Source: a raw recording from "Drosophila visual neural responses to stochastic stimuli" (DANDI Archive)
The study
The authors image neurons of the motion-detection circuit in the optic lobe of living fruit flies shown visual stimuli, and alter ion channel expression in single cell types to ask how the timing of excitatory and inhibitory inputs relates to the speed tuning of motion detection. Mi1 is a medulla neuron that excites the direction-selective T4 cells.

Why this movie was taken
It is one of many recordings, from control and manipulated flies, collected to measure visual responses of the cell types; it was not chosen for what it shows. Female control fly, no manipulation listed (Mi1_GC6f). Mi1 neurons carry GCaMP6f, brighter when calcium rises. One two-photon fluorescence panel, 930 nm excitation. Excerpt of raw frames 6155-6934 of 11576, four averaged per movie frame: 195 frames, 0 to 59.69 s, about 0.31 s apart (assuming 13 Hz; the series header says 3 Hz, taken as an error). Averaging hides faster changes. Stored frames appear already motion-corrected, so jumps or black margins may be artefacts; 1 px smoothing, fixed contrast, no bleaching correction. Stimulus content and timing in this clip are not stored; horizontal stripes or uniform flicker are probably stray stimulus light. Scale not recorded; orientation may be rotated or mirrored.

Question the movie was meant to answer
Does calcium in Mi1 neurons change over time during a visual-stimulus session, and if so where and with what time course?

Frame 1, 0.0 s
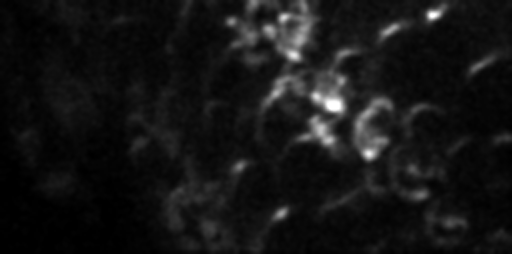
Mi1 neurons are columnar cells of the fly medulla, roughly one for each point in visual space. In other work, photoreceptors drive L1, whose glutamate inhibits Mi1; when light increases, L1 releases less, Mi1 depolarizes, and calcium enters. Mi1 then releases acetylcholine onto T4 dendrites in the deepest medulla layer, supplying one of the differently timed inputs that T4 compares to detect the direction of moving bright edges. How fast Mi1 calcium rises and decays therefore bears on which speeds T4 prefers. This control fly, with no ion channel manipulation, provides the unaltered reference.

Here, GCaMP6f fills Mi1 neurites as compact, knotted terminals, curved branches and short rod-like segments, with dark, unlabelled neuropil between them. The knots and partial rings are probably arbor branches within single columns, and the rods are probably connecting neurites passing obliquely through the optical plane; layer identity cannot be read from this view. A few varicosities are far brighter than their neighbours, while processes on the opposite side of the field are faint.

That unevenness could mean higher calcium, more indicator, or more membrane in focus. One frame cannot separate these, so this is only the starting level against which changes at fixed places will be judged.

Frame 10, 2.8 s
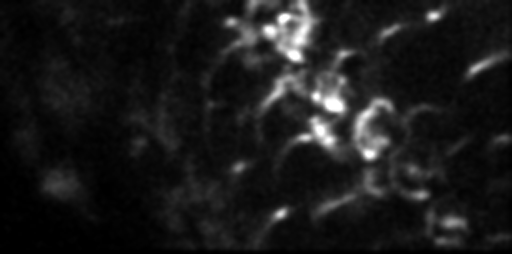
Mi1 terminals may hold more calcium than at the start, but these three seconds do not establish a clear response. The large knotted arbor, crossed terminal and ring arbor end about half brighter, yet most of that gain comes in the first 0.3 s and in one jump just before the current frame; in between they waver by 10 to 20% without a trend. The crossed terminal, for example, brightens by 0.6 s, weakens at 0.9 s and recovers. The last jump reaches nearly every process in the field, which could be a common input or tissue moving briefly into focus.

Neighbouring processes also disagree. Two oblique neurites about double in brightness and look longer, and a diffuse patch farther out triples, while another rod and the faint arbor on the dim side fade. Mi1 columns could differ because each sees a different point in space, but a neurite that seems to lengthen this quickly more likely lies better within the optical plane after slight tissue movement. Calcium changes and a small focus shift are probably mixed here.

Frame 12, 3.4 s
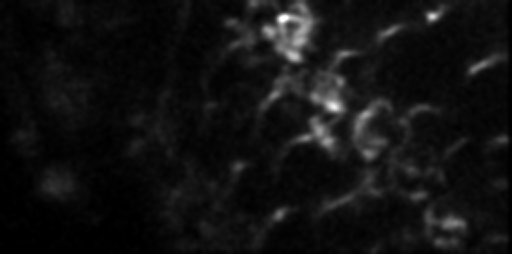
Calcium probably falls together in several neighbouring Mi1 columns. Within about 0.6 s the crossed terminal, the paired varicosities beside it, the hooked branch, the ring-shaped arbor and the large knotted arbor lose between a third and a half of their signal while keeping their positions and outlines. Both the crossed terminal and the ring arbor lose somewhat more in the first 0.3 s than in the second, so these columns empty in step.

The fall is not uniform. The paired terminal near the field's corner loses only about a tenth, and the thin arc beside the ring arbor holds its level and stands out as its neighbours fade, so a simple drop in illumination is unlikely. The rod-like neurites do dim, by about a quarter to two fifths, so a slight focus shift probably still contributes.

In other work, dimming light makes L1 release more glutamate, closing down Mi1's calcium entry; the end of a brightening response would look similar. Either could produce this shared decline, with GCaMP6f's own decay slowing it, but without stimulus timing neither can be assigned.

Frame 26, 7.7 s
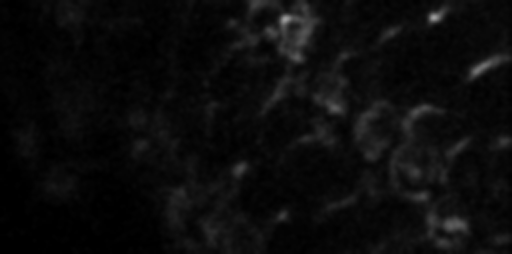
Calcium in many Mi1 arbors probably drains in two stages, so the dip at 3.4 s was a first step down and not a brief trough. Until 5.2 s the crossed terminal, ring arbor and hooked branch stay at about a third to a half of their 2.8 s level, while the large knotted arbor and paired varicosities hold up better but flicker. A step at 5.5 s lifts nearly every process for less than a second. From 6.2 s all the arbors then fall together, and by 7.7 s the knotted arbor has lost over 60% and the crossed terminal is barely visible.

A drop shared by several columns fits a common input, perhaps L1 glutamate inhibiting Mi1 as light falls, with the indicator's decay setting part of the slope. The collapse is shallower in the far-edge neurite, the varicosity beyond the knotted arbor and the thin arc beside the ring, which keep about two thirds of their signal, so a simple loss of excitation light is unlikely. They dim too, however, and the far-edge neurite dips to about a third at 7.4 s before partly recovering, so tissue moving through focus probably contributes.

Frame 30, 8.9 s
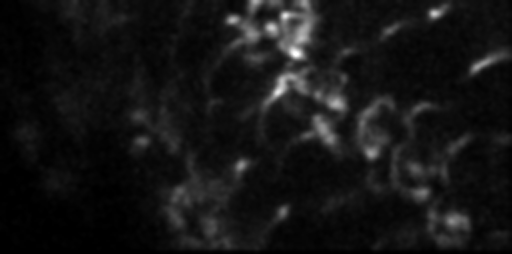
Calcium probably surges back into the Mi1 arbors that had just emptied, which shows that the collapse was reversible. The trough lasts to about 8.0 s. Recovery begins weakly by 8.3 s, then climbs steeply through 8.6 and 8.9 s in the knotted arbor, the hooked branch below it, the paired varicosities, the crossed terminal and the ring arbor, which rise two- to fourfold in under a second and have not visibly peaked.

The far-edge neurite gains only about a fifth and the thin arc beside the ring does not change, so excitation light did not simply return. Brightening light could relieve L1's inhibition of several Mi1 columns together, letting calcium enter, but the stimulus is unknown.

The faint arbors on the opposite side join in: they are already brighter by 8.3 s and more than double by 8.9 s. They may belong to columns receiving the same input slightly earlier, although a tilt of the tissue that brings that side into focus is also possible.

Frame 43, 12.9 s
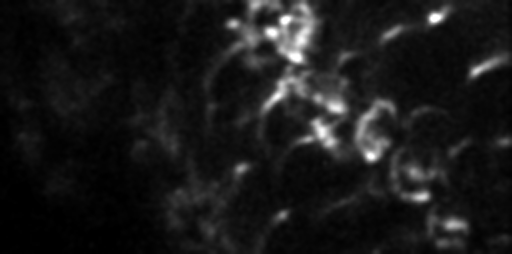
Calcium in the Mi1 arbors probably stays raised after the surge at 8.9 s, rippling about every two seconds without emptying. The crossed terminal and paired varicosities lose about two fifths by 10.2 s and the knotted arbor only about a quarter by 10.8 s, and none returns to its 7.7 s trough. They recover by 11.1 s, sag modestly until 12.3 s, then gain about half again within 0.6 s, to well above their 8.9 s level. In other work Mi1 calcium peaks at light onset and then holds a plateau while the light lasts (PMC13211874); fluctuating light acting through L1 could add such ripples, but the stimulus remains unknown.

The last jump is not purely calcium. Processes sharpen after looking blurred at 12.3 s, and the far-edge neurite more than doubles, more than any central arbor. The thin arc and the faint arbors opposite, which had faded since 8.9 s, regain part of their signal in the same step. A gain shared so widely probably includes tissue coming back into focus, riding on calcium that was already high.

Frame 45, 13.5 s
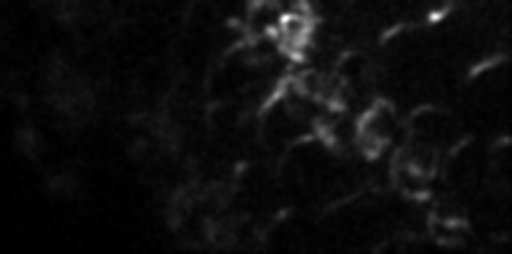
Calcium probably drains from the Mi1 arbors as fast as it last rose, ending the raised level of the past five seconds. The crossed terminal, the paired varicosities and the bright knot at the base of the ring arbor lose 60 to 65% of their signal in two successive steps within 0.6 s, while keeping their positions. The large knotted arbor loses about two fifths, and one of its knots stays bright. The fall comes ten seconds after the one at 3.4 s.

Falling light could restore L1's inhibition. In other work Mi1 calcium settles on a plateau during light and returns to baseline when the light goes off (PMC13211874), so a loss this deep fits light offset better than a response that limits itself. GCaMP6f decay over a few hundred milliseconds would further slow the visible decline.

The loss reaches beyond these columns. The far-edge neurite, the curved and corner terminals and the faint arbors opposite lose about half, and the thin arc and the varicosity beyond the knotted arbor about a third. Many of them had brightened together just before, so tissue slipping out of focus probably adds to the drop.

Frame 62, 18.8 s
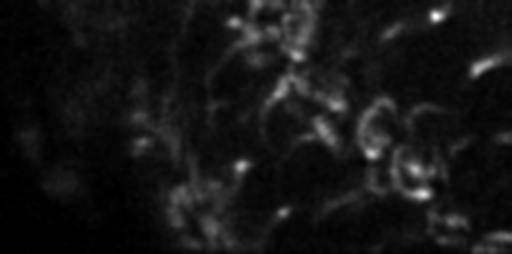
Mi1 calcium probably completes two more cycles, a small one and then a large one. Most arbors keep emptying until 14.5 s, partly refill by 15.4 to 16.0 s, sink to a deep trough at 16.9 to 17.8 s, nearly ten seconds after the last deep trough, then surge within a second. The columns did not share the small refill equally: the curved terminal below the thin arc and the corner terminal doubled by 15.1 s, while the crossed terminal stayed weak. Neighbouring columns could differ this way if each sampled light at a different point in space. The far-edge neurite beside them rose even more, however, so that side of the field probably also came into focus.

The last surge is broader, reaching the faint arbors opposite, which double by 18.5 s, so they may respond too. Yet the crossed terminal returns as a compact rod, a process appears beside the ring arbor's base, and the large arbor's brightest knot does not recover. Mi1 neurites do not remodel in a second, so a changed focal plane probably contributes. The thin arc gains only about a third while the central arbors rise about threefold, so the surge is not uniform brightening.

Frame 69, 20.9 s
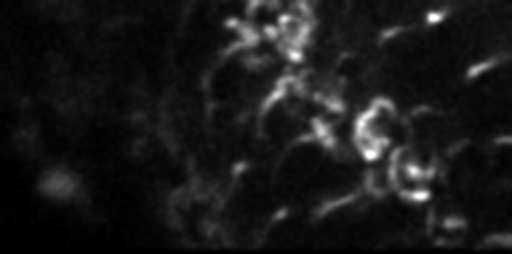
Calcium probably keeps building in the central Mi1 columns, in steps more than in one surge. Nearly all of them brighten together at 20.0 s, ease, and brighten again by 20.9 s, so a common input may still act. They differ in how much they gain. The ring arbor climbs from 18.8 s onward and more than doubles, and the large knotted arbor gains about two thirds and regains the bright knot missing at 18.8 s. The crossed terminal regains its crossed form and most of its gain by 19.1 s, and the paired varicosities gain only about a third. Each column could be sampling different light, or they could differ in how quickly they clear calcium.

The faint arbors opposite fade over the same two seconds, and the small varicosities near them lose half their signal, while a diffuse patch beyond them triples and an oblique neurite below the crossed terminal doubles and sharpens. Such gradual, opposed changes across the field suggest the tissue is tilting or drifting through focus. That weakens my suggestion that the opposite arbors responded at 18.8 s, and probably contributes to the ring arbor's gain.

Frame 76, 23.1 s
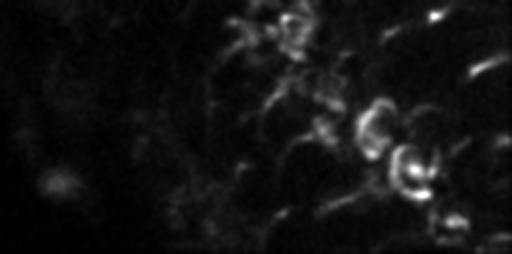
Mi1 calcium probably rises to a higher level, holds for about a second, then falls quickly. After slight dimming at 21.2 s, the ring arbor and especially the curved terminal below the thin arc brighten by 21.5 s and stay bright through 22.5 s. The crossed terminal and paired varicosities peak last, near 22.5 s. Sustained light could hold calcium up this way, with columns peaking separately if each views a different point, but the stimulus is unknown.

Decline begins in the crossed terminal and hooked branch by 22.8 s and reaches most arbors by 23.1 s, about ten seconds after the fall at 13.5 s. The crossed terminal and paired varicosities lose half of their 22.5 s signal and the ring a third, falling below its 20.9 s level, whereas the curved and corner terminals lose a quarter and remain above theirs. Their outlines barely change, favouring calcium. The far-edge neurite, however, rises by the same three fifths as the curved terminal and then loses a third, as much as the ring. It shares the curved terminal's side of the field, so some of this rise and fall is probably drift in focus.

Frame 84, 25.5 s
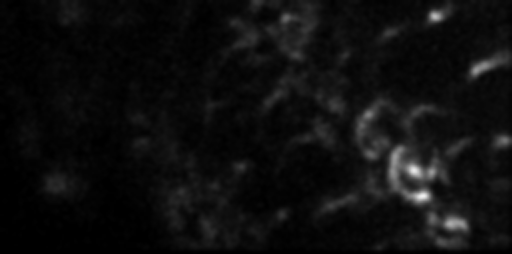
Mi1 calcium probably pauses and then drains across many columns, so the decline at 23.1 s was the first stage of a longer emptying. The knotted arbor, ring arbor and hooked branch recover by 24.6 s to only about three quarters of their 22.5 s level, and the crossed terminal hardly recovers at all. The ring and crossed terminal then lose about 60% of their signal within 0.9 s, the larger part by 25.2 s, while keeping their positions. The two stages recall the emptying between 3.4 and 7.7 s. Renewed L1 inhibition could cause this, with GCaMP6f decay slowing what is seen; a self-limiting response is less likely, because in other work Mi1 holds a plateau while light lasts (PMC13211874).

The curved and corner terminals dim less in proportion, by about two fifths, perhaps because their columns see different light, clear calcium more slowly or hold more indicator. The far-edge neurite on their side loses about as much, so focus could set this difference too. The thin arc loses only about a quarter, so lost excitation light cannot explain everything.

The faint arbors opposite rise by 24.0 to 24.6 s and fall with the rest, which interrupts the steady fading I described and revives the possibility that they respond too.

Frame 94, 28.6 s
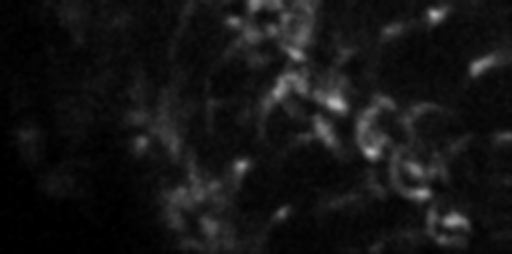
Mi1 calcium probably sinks to a third deep trough, about ten seconds after the last, and then surges, this time with the columns strongly out of balance. The crossed terminal, ring arbor and large knotted arbor stay low from 26.2 s, recover slightly at 27.1 s and reach their minimum at 27.7 s. The curved terminal drains more slowly, step by step over the same two seconds, which would fit slower calcium clearance or a different view of the stimulus. The far-edge neurite drains in parallel and by the same three fifths, however, so the two may simply be leaving focus together.

Refilling begins by 28.0 s, and by 28.6 s the knotted arbor, hooked branch, paired varicosities, crossed terminal and ring base have risen about three- to fivefold. The arbors opposite brighten early too, more than doubling, strengthening the case that they respond. The curved terminal recovers only slightly and stays at about half its 25.5 s level. Light rising over only some columns' receptive fields could explain this. The surge still reaches nearly every process: the far-edge neurite, oblique neurite and field-edge varicosity double and the thin arc gains over half, so tissue coming into focus probably adds to it.

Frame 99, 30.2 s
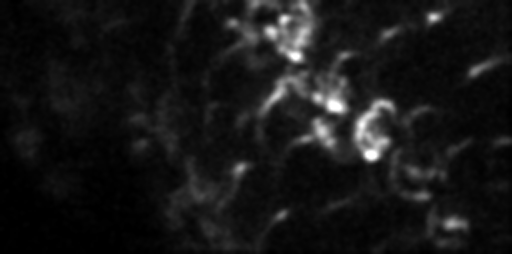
Calcium probably keeps climbing in a central group of Mi1 columns while others fail to join, so the imbalance at 28.6 s deepens. The ring arbor and paired varicosities brighten in steps and become brightest by 29.8 s, holding through 30.2 s. The large knotted arbor lags, gaining most of its signal only at 29.8 s, when its bright knots return. The hooked branch instead reaches its level by 28.9 s and stays there. Staggered timing like this would fit light reaching different columns' receptive fields at different moments, relieving L1's inhibition in turn.

The curved terminal, right beside the ring arbor, weakens by about a quarter, and the corner terminal and far-edge neurite dim too, so that side of the field may be leaving focus. Because the ring brightens after 29.2 s with little change in outline, calcium is a likely part of its gain. The first step at 28.9 s is less secure, as processes across the field also sharpened.

The opposite arbors fade steadily as the central ones rise, much as at 20.9 s, which weakens my case at 28.6 s that they respond and again suggests tilt or focus drift.

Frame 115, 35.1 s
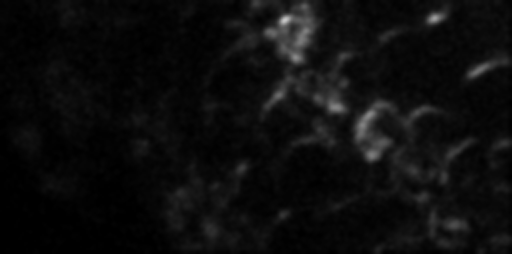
Mi1 calcium in the central columns probably stays high through repeated peaks until about 33 s, then drains in stages toward another trough. After slight dimming at 31.1 s, the knotted arbor, hooked branch, paired varicosities, crossed terminal and ring arbor brighten sharply by 31.7 s and again at 32.9 s, when the ring is at its brightest. They are weaker by 33.5 s, ten seconds after the previous fall. The crossed terminal keeps falling at 34.2 s while the ring and knotted arbor pause, and all drop steeply by 35.1 s. This staged decline outlasts GCaMP6f's usual decay, so it probably tracks falling input, such as returning L1 inhibition, with columns clearing calcium at different rates or seeing different light.

The far-edge neurite moves the other way at first: it is weak at the 31.7 s surge and more than doubles by 34.5 s while the crossed terminal empties. Lost excitation light or bleaching therefore cannot explain the early part of the decline, but a focus shift could accompany it. The step at 35.1 s is different, because the far-edge neurite, the thin arc and the opposite arbors all lose signal with the rest, so part of it is probably movement of the tissue.

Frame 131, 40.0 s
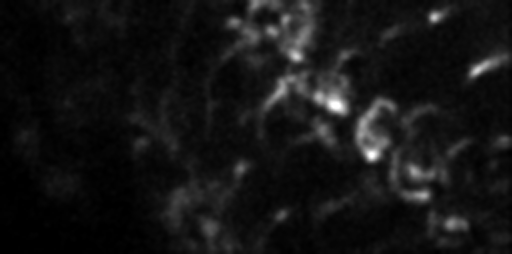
Mi1 calcium probably bottoms out near 36.6 s, nearly ten seconds after the last trough, and then refills in three quick bursts. At 36.9, 38.8 and 40.0 s the paired varicosities jump within 0.3 to 0.6 s and lose part of the gain in between, each burst ending higher than the one before. The hooked branch, ring arbor and knotted arbor follow the last two more strongly than the first. Brightening light lifting L1's inhibition could raise the level, but the bursts reach nearly every process in the field, including the opposite arbors, so brief tissue movement probably shapes them.

The columns refill unequally. The crossed terminal stays almost empty until 38.2 s and at 40.0 s has only about a third of its 31.7 s signal, while the paired varicosities are already bright. The curved and corner terminals rise at 36.9 s together with the far-edge neurite, which nearly triples by 37.2 s, so that side probably came into focus first; columns viewing different points remain possible.

The knotted arbor comes back with extra beads on one side and without its former brightest knot, as the thin arc fades. Such changes probably reflect a new focal plane.

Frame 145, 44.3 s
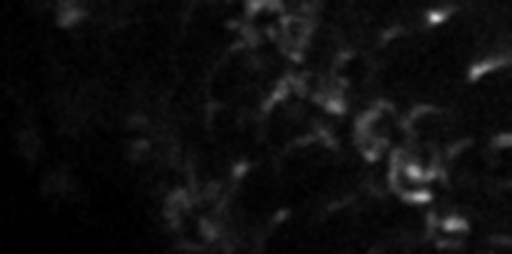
Mi1 calcium in the central columns probably stays high for nearly three seconds, then drains within about 1.5 s. The paired varicosities and ring arbor remain bright from 40.0 to 42.8 s apart from a sag of a quarter to a third at 41.2 s, and the crossed terminal peaks late, at 42.8 s. At 43.1 s, again about ten seconds after the previous fall, the paired varicosities, knotted arbor and crossed terminal lose over a third of their signal in one 0.3 s step. All have dimmed further by 44.3 s, in place and with little change in outline outside the knotted arbor. Sustained light followed by returning L1 inhibition could produce this hold and fall.

After a brief dip at 43.1 s the curved and corner terminals instead brighten through the collapse, as do the far-edge neurite and the thin arc, which were weak around 42.2 s. This group shares one side of the field and also strengthened around 37.5 s, so focus probably drives much of what it does. A diffuse patch appearing on the opposite side by 44.3 s also points to tilt, although columns viewing different light could contribute.

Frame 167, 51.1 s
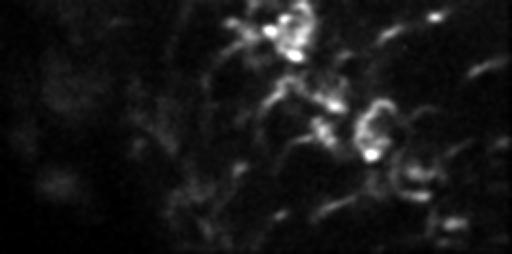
Mi1 calcium in the central columns probably keeps draining to a long, deep trough, then refills in about 2.5 s to one of its higher levels. The hooked branch, crossed terminal, ring arbor and knotted arbor are lowest from about 47.1 to 48.6 s, roughly ten seconds after the trough at 36.6 s. A first step at 48.9 s doubles the ring's base; an uneven climb follows, and a last step at 51.1 s adds 60 to 70% to all of them, filling the knotted arbor most dramatically. Positions and outlines largely hold, and the far-edge neurite gains only about a tenth in that last step, favouring calcium. Such a climb outlasts GCaMP6f's rise time, so it probably follows increasing input, such as L1 inhibition lifting as light grows.

The curved terminal stays bright until 46.5 s, bottoms out at 48.6 s and then refills with the others, reaching most of its 44.3 s level by 49.5 s. It empties later than the ring beside it but does not refill later. Its column could see different light, but the far-edge neurite follows the same course, while the oblique neurite below the crossed terminal sharpens and diffuse patches appear on the dim side. Refocusing therefore probably contributes. The opposite arbors do not join the refill.

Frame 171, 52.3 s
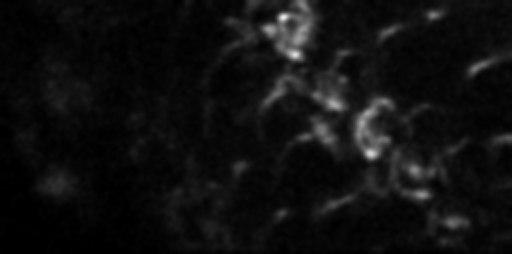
Calcium probably begins to leave the central Mi1 columns as soon as the refill ends, so the level at 51.1 s was a peak with no visible plateau. The columns leave it in sequence. The crossed terminal is already weaker at 51.4 s, and the knotted arbor and hooked branch decline in steps. The paired varicosities and the bright ring base hold much of their signal until 52.0 s, then drop clearly by 52.3 s. Positions and outlines persist, which favours calcium. Returning L1 inhibition could start the fall, or Mi1 could be settling from an onset peak, as it does under steady light in other work (PMC13211874); columns may also see different light or clear calcium at different rates.

The curved terminal moves differently, gaining about a fifth until 51.7 s before dimming with the rest by 52.3 s. The far-edge neurite does the same, brightening and then returning to its 51.1 s level, and another neurite along that edge briefly lengthens, while the opposite arbors fade mainly in the first 0.3 s. This seesaw across the field again suggests slight tilt, so part of the central loss may be refocusing; uniformly lost excitation light would not first brighten that edge.

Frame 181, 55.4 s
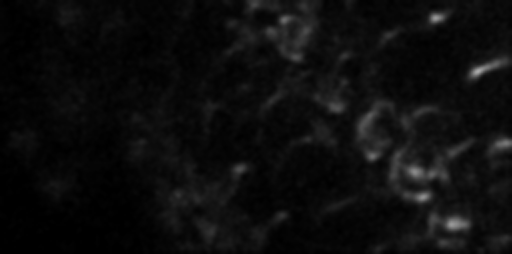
Mi1 calcium in the central columns probably rebounds once more and then drains into another deep trough, so the dip at 52.3 s was a brief sag. The paired varicosities and ring arbor return to about their 51.1 s level by 52.6 s, while the knotted arbor regains only about 70% of its own. All ease by 53.2 s and lose about half or more of what remains by 53.8 s, ten seconds after the fall that began at 43.1 s. A slower decline follows to 55.4 s, leaving the crossed terminal barely visible. Positions and outlines hold, favouring calcium: returning L1 inhibition could cut its entry, with clearance and GCaMP6f decay shaping the fall.

The steep step is not purely local, because the curved terminal and the arbors opposite also dim at 53.8 s. By 54.5 s, however, the curved and corner terminals, thin arc and far-edge neurite have brightened while the central columns keep fading, and the whole field flickers up briefly at 55.1 s. This repeats the pattern near 44 s. Columns viewing different light could explain it, but the arc and neurite joining in suggests a recurring focus shift contributes.

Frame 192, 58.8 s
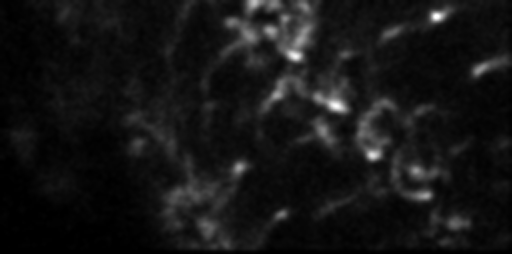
Mi1 calcium in the central columns probably keeps draining to a deep trough at 57.5 to 57.8 s, about ten seconds after the one near 47.4 s, then surges within about one second. The knotted arbor, hooked branch and paired varicosities lead, having doubled by 58.2 s, and reach about five times their trough level by 58.8 s. The ring arbor is still dim at 58.2 s and fills to three times its trough level by 58.8 s. These processes brighten in place, and the far-edge neurite gains far less in proportion, so calcium is the likelier explanation. Light returning could lift L1's inhibition from several columns, with the ring's column seeing it slightly later or crossing a threshold for calcium entry later.

The arbors opposite brighten as early as the leaders, much as at 28.6 s, which again strengthens the case that they respond. The curved terminal drains slowly, then doubles back to its 55.4 s level by 58.8 s, while the corner terminal stays well below its own. Their columns may see different light, but another neurite along that edge weakens to a third, so the recurring focus shift probably contributes.

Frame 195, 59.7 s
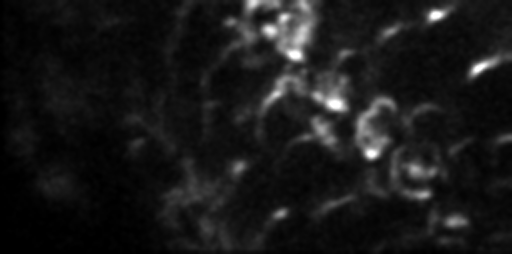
Mi1 calcium in the central columns probably keeps rising after the 58.8 s surge, but more gradually, and it has not visibly peaked when the clip ends. The ring arbor fills step by step within an unchanged outline, while the knotted arbor and paired varicosities pause near 59.4 s and are brightest at 59.7 s. Continued relief from L1's inhibition could sustain this climb.

Part of the gain is probably refocusing. The far-edge neurite doubles, more than any central arbor, the oblique neurite sharpens, and the hooked branch and the crossed terminal's side process lengthen, faster than neurites grow. The opposite arbors fade meanwhile, as at 30.2 s, which weakens my 58.8 s case that they respond.

Over the minute, Mi1 calcium probably does change, most convincingly as reversible swings that recur about every ten seconds in the central columns. They fall near 3.4, 13.5, 23, 33.5, 43 and 53.6 s and spend about half of each cycle high, with shorter ripples on top. Such regularity suits input timed by the stimulus, but without its record the swings cannot be assigned to light, and recurring tilt leaves differences between columns uncertain.

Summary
Mi1 neurons report brightening in one column each: in other work, light lowers L1's glutamate release, Mi1 depolarizes, calcium enters, and Mi1 excites T4. GCaMP6f shows calcium probably rising and falling about every ten seconds in a central group of columns (knotted arbor, hooked branch, paired varicosities, crossed terminal, ring arbor). They fell near 3.4, 13.5, 23, 33.5, 43 and 53.6 s, were lowest near 7.7, 17, 27.7, 36.6, 47.4 and 57.7 s, and refilled each time, some within a second (8.9, 28.6, 58.8 s), others in steps over 2.5 to 3.5 s (40.0, 51.1 s). High phases lasted about five seconds and carried ripples; some falls came in two stages (3.4 and 7.7 s, 23.1 and 25.5 s). The curved and corner terminals did not follow this cycle, staying bright at 25.5 and 44.3 s. The knotted arbor and hooked branch end about as bright as they began, and the rest are still rising, so bleaching does not explain the losses. Neurites that appeared, sharpened or lengthened within a second show that focus also shifted.

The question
Partly answered. Calcium in Mi1 probably does change, most convincingly in the central columns, as a cycle of about ten seconds, roughly half high and half low. The frames at 12.9 and 59.7 s show them full; those at 25.5 and 44.3 s show the same arbors dim in the same places, while the curved and corner terminals and far-edge neurite stay bright. That selectivity argues against changing illumination or bleaching. A similar period appears in four of five other recordings compared, including one from the same fly and three from other flies, one of which carries the NaChBac manipulation, so a timed stimulus is more likely than spontaneous activity. Alternating 5 s bright and 5 s dark flashes, used for Mi1 elsewhere (PMC13211874), would fit, but the stimulus record is needed to call these visual responses. All periods assume 13 Hz. Recurring tilt leaves amplitudes, column differences and the weak opposite arbors uncertain, and averaging and GCaMP6f kinetics hide Mi1's true speed.

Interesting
1. The central columns cycle together about every ten seconds, with no measurable lag between them. Timed light acting through L1 is the simplest cause; an internal rhythm is less likely because different flies share the period. Confidence is high that the cycle exists here, moderate that it is visual. Align the trace with the stimulus log and compare with darkness.

2. The curved terminal drains later than the ring arbor beside it (25.5 to 28.6 s, 44.3 to 48.6 s) and lacks a clear ten-second cycle. Its column may view a different point or clear calcium differently. Confidence in that is low, because the far-edge neurite on the same side follows much the same course, which suggests focus. Map receptive fields, then give full-field flashes with a calcium-insensitive reference fluorophore and volumetric imaging.

3. Brief jumps shared by nearly every process, as at 12.9, 36.9 and 55.1 s, ride on the slower cycle. Fly movement could shift the brain and also alter Mi1 activity through arousal; rapid stimulus changes could act on all columns too. Confidence in any one cause is low. Film behaviour while imaging both Mi1 calcium and a reference fluorophore.

